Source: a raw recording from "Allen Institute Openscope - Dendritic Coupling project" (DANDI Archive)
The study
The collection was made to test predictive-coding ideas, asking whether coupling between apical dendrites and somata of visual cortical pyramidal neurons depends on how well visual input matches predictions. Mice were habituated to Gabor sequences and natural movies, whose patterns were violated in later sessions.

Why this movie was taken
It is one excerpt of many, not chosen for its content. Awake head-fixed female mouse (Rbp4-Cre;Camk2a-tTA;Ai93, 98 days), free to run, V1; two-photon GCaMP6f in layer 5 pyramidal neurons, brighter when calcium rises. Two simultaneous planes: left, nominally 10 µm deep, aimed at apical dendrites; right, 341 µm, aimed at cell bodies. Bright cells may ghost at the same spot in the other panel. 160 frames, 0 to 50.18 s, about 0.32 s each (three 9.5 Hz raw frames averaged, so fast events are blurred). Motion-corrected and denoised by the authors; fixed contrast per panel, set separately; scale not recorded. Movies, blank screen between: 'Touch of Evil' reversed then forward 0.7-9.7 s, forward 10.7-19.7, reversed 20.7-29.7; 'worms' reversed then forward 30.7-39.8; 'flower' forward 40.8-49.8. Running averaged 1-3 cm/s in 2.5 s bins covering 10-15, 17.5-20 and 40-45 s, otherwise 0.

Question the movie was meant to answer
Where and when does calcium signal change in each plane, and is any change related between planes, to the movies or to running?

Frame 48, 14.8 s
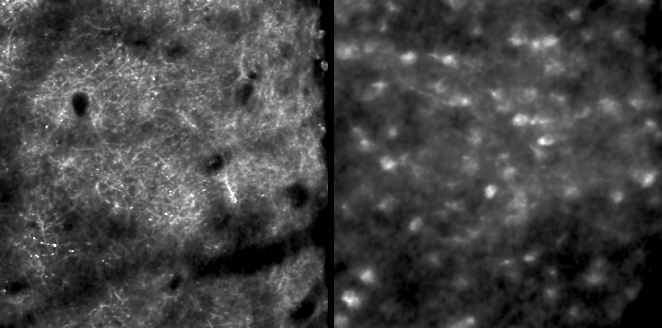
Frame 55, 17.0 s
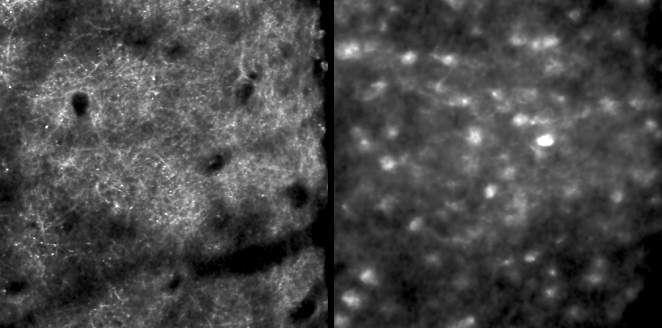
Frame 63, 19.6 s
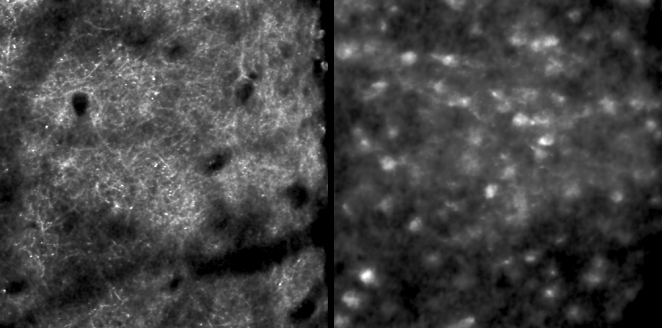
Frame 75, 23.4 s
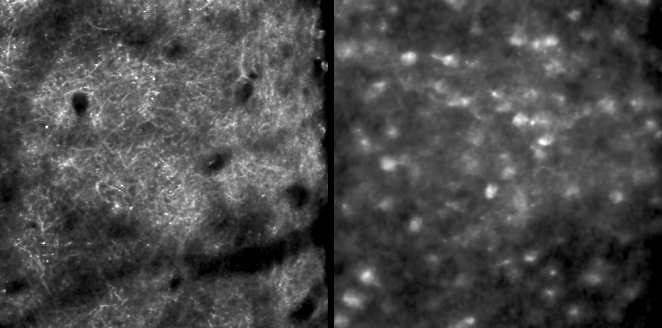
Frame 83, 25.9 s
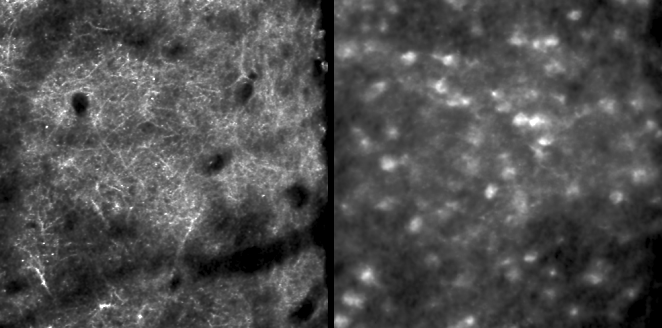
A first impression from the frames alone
All four firings of the best-paired branch/deep-element set fall in, or just before, a running bin. Frames and background: the set fires at 12.0, 18.6-18.9, 39.8 and 42.0 s; running bins are 10-15, 17.5-20 and 40-45 s, about a quarter of the movie. Three events lie inside and the fourth only about 0.2 s before a bin. No firing of this set is noted in the 20-38 s of recorded stillness. The summary tests total dendritic area against running, which would hide one running- or arousal-linked neuron among indifferent ones. Inference: a behavioural-state-dependent unit engaged at both levels. Clip identity differs (Touch of Evil forward, end of worms, flower), which weakens a single-scene account. Post hoc, and the four events come from only three bouts. Running from 42.9 to 45 s does not re-engage it, so running is not sufficient.

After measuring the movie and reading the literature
Paired dendrite and deep spot also fire in stillness
A dendrite near the surface of a mouse's visual cortex and a small deep structure lit up together four times in or just before bins with running, but the same pair also lit up twice in recorded stillness three days earlier, so it does not need running, and six events are too few to say whether running makes it likelier to fire.

The claim that fits the counts is narrow: this pair does not need running. Of six joint events in two clips of one mouse, three fall in running bins and three do not, one of those 0.23 s before a running bin. Whether running, arousal or run preparation makes firing likelier is untested, because unbinned speed, pupil and full sessions are not available here.

Seen. In the main clip a branch system and a small deep element share four large peaks, at 12.0, 18.9, 39.8 and 42.0 s, 10 to 47 times the noise. Masks made from any other event give the same four, and the deep element is the best deep partner. The image shifts by at most 0.1 px and the two structures do not overlie, so ghosting is ruled out. The third event starts rising more than 1 s before the running bin, earlier than the first reader noted.

Three days earlier the same shapes were found again at registered positions and fired together at 21.5 and 24.3 s, both in zero-speed bins (template r 0.58 and 0.57; null maximum 0.40). That excludes confinement to running bins. Two weeks earlier no event was seen in either state, though the branch may have been out of plane.

Undecided. Strict pooled p is 0.20. Yet running fills only 22.5% of the two clips, so the rate is 3.4 times higher in running (P = 0.13), and post hoc lead windows give p 0.03-0.04. My first report overstated the case: the pair does not fire equally often in stillness, and its silence in earlier running means little, since small events were detected there in 44% of running frames against 86% of still ones. A population rise near running could carry the link (2.9 times with the set masked, p = 0.006), but drops to 2.1 times, p = 0.09, without 38-43 s.

Processing. The 50 s excerpt could by itself have produced the apparent exclusivity: it samples 480 of 37,408 raw frames and three running bouts. Bins of 2.5 s can hide brief or small movements and misplace onsets. Three-frame averaging and denoising blur onset order and could lengthen the early rise, but cannot create matched tree shapes on two days. Projection is not involved; the panels are single planes.

Inferred, not shown: that branch and deep element are one layer 5 neuron, and any cause. Tuft-deep co-firing, loss of small events towards the tuft, and more activity without altered coupling in locomotion are already described in V1 layer 5 (PMC6974354). Nothing is established here beyond that.

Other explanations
1. Fires only in or within 0.3 s before running: excluded for the recorded 2.5 s bins by 2 of 6 events. Zero bins may hide small movements. About 3%.
2. Biased towards running, arousal or run preparation beyond the population: rate ratio 3.4 (P = 0.13) and the lead-window p values for; strict p = 0.20 and post hoc choice against. Untested. About 30%.
3. Film-locked: 18.9 s is film time 8.24 s of 'Touch of Evil' forward; 21.5 s in rec_15985432 is equivalent film time 8.34 s in reverse. Against: no large event at the matching reversed moment in the main clip, and the other four events match no common frame. About 5%.
4. Artefact of motion, crosstalk or display: no support. About 2%.
One cell or two (a separate question): the deep element is the best partner on both days (r 0.97 and 0.74), but no trunk is traced. In rec_15985432 the deep element rises without a visible tree at 25.9 s (7.3 MAD, in a running bin) and 8.5 s (4.7 MAD), which fits soma-to-tuft attenuation, two cells, or a tree signal below detection.

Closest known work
Nearest: PMC6974354, Francioni 2019 (opened, passages). Same: V1 layer 5 tuft and deeper compartments in awake mice, tuft branches co-fire (r at least 0.92), visual stimulation and locomotion raise activity but not coupling, small events are lost from soma to tuft. Differs: identified neurons there; here pairing is inferred from six joint events. Left as new: nothing established; only an untested lead-before-running idea.
PMC8967903 (opened, passages): neurons, Rbp4 layer 5 included, vary in running correlation, positive, negative and non-monotonic. Differs: no tuft-soma pairs.
PMC9481246 (opened, passages): behavioural modulation contributes to changes across movie repeats. Thematic only.
PMC10860604 and PMC10192216 (opened, passages): related project, same mouse line, no matching claim in what I read.

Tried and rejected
Rejected: crosstalk, lateral motion, saturation; masks tuned to one event (leave-one-out); misregistration (514 null templates); simple film locking.
Against my reading: rate ratio 3.4; lead windows at p 0.03-0.04; detection in rec_15985432 lower in running than stillness (44% against 86% at 75 units); frame match falls to 0.84 in its running bins, so z-motion can hide events. A lower-branch peak at 0.6 s there (5.1 MAD) had no long-branch or deep peak and is not counted.
Population running effect: active-area ratios above 1 in 10 of 10 panels of five movies, but circular p below 0.05 in only 5 of 10. Event counts: main superficial 27 of 44 near running, p 0.006; main deep 32 of 76, p 0.12; rec_15985336 p 0.18 in both panels. These events include the set and motion may add false ones; p = 0.006 is the smallest value 160 shifts allow.
rec_15985336, no events in 10 s of running or 40 s of stillness: injected 75-unit events were found in 74% and 83% of frames, but this assumes the branch is in plane, and left-panel registration was weaker (0.62-0.66). The z-motion explanation of the 25.9 s deep-only event is not supported (frame correlation 0.972, between frames 69 and 78), not excluded.

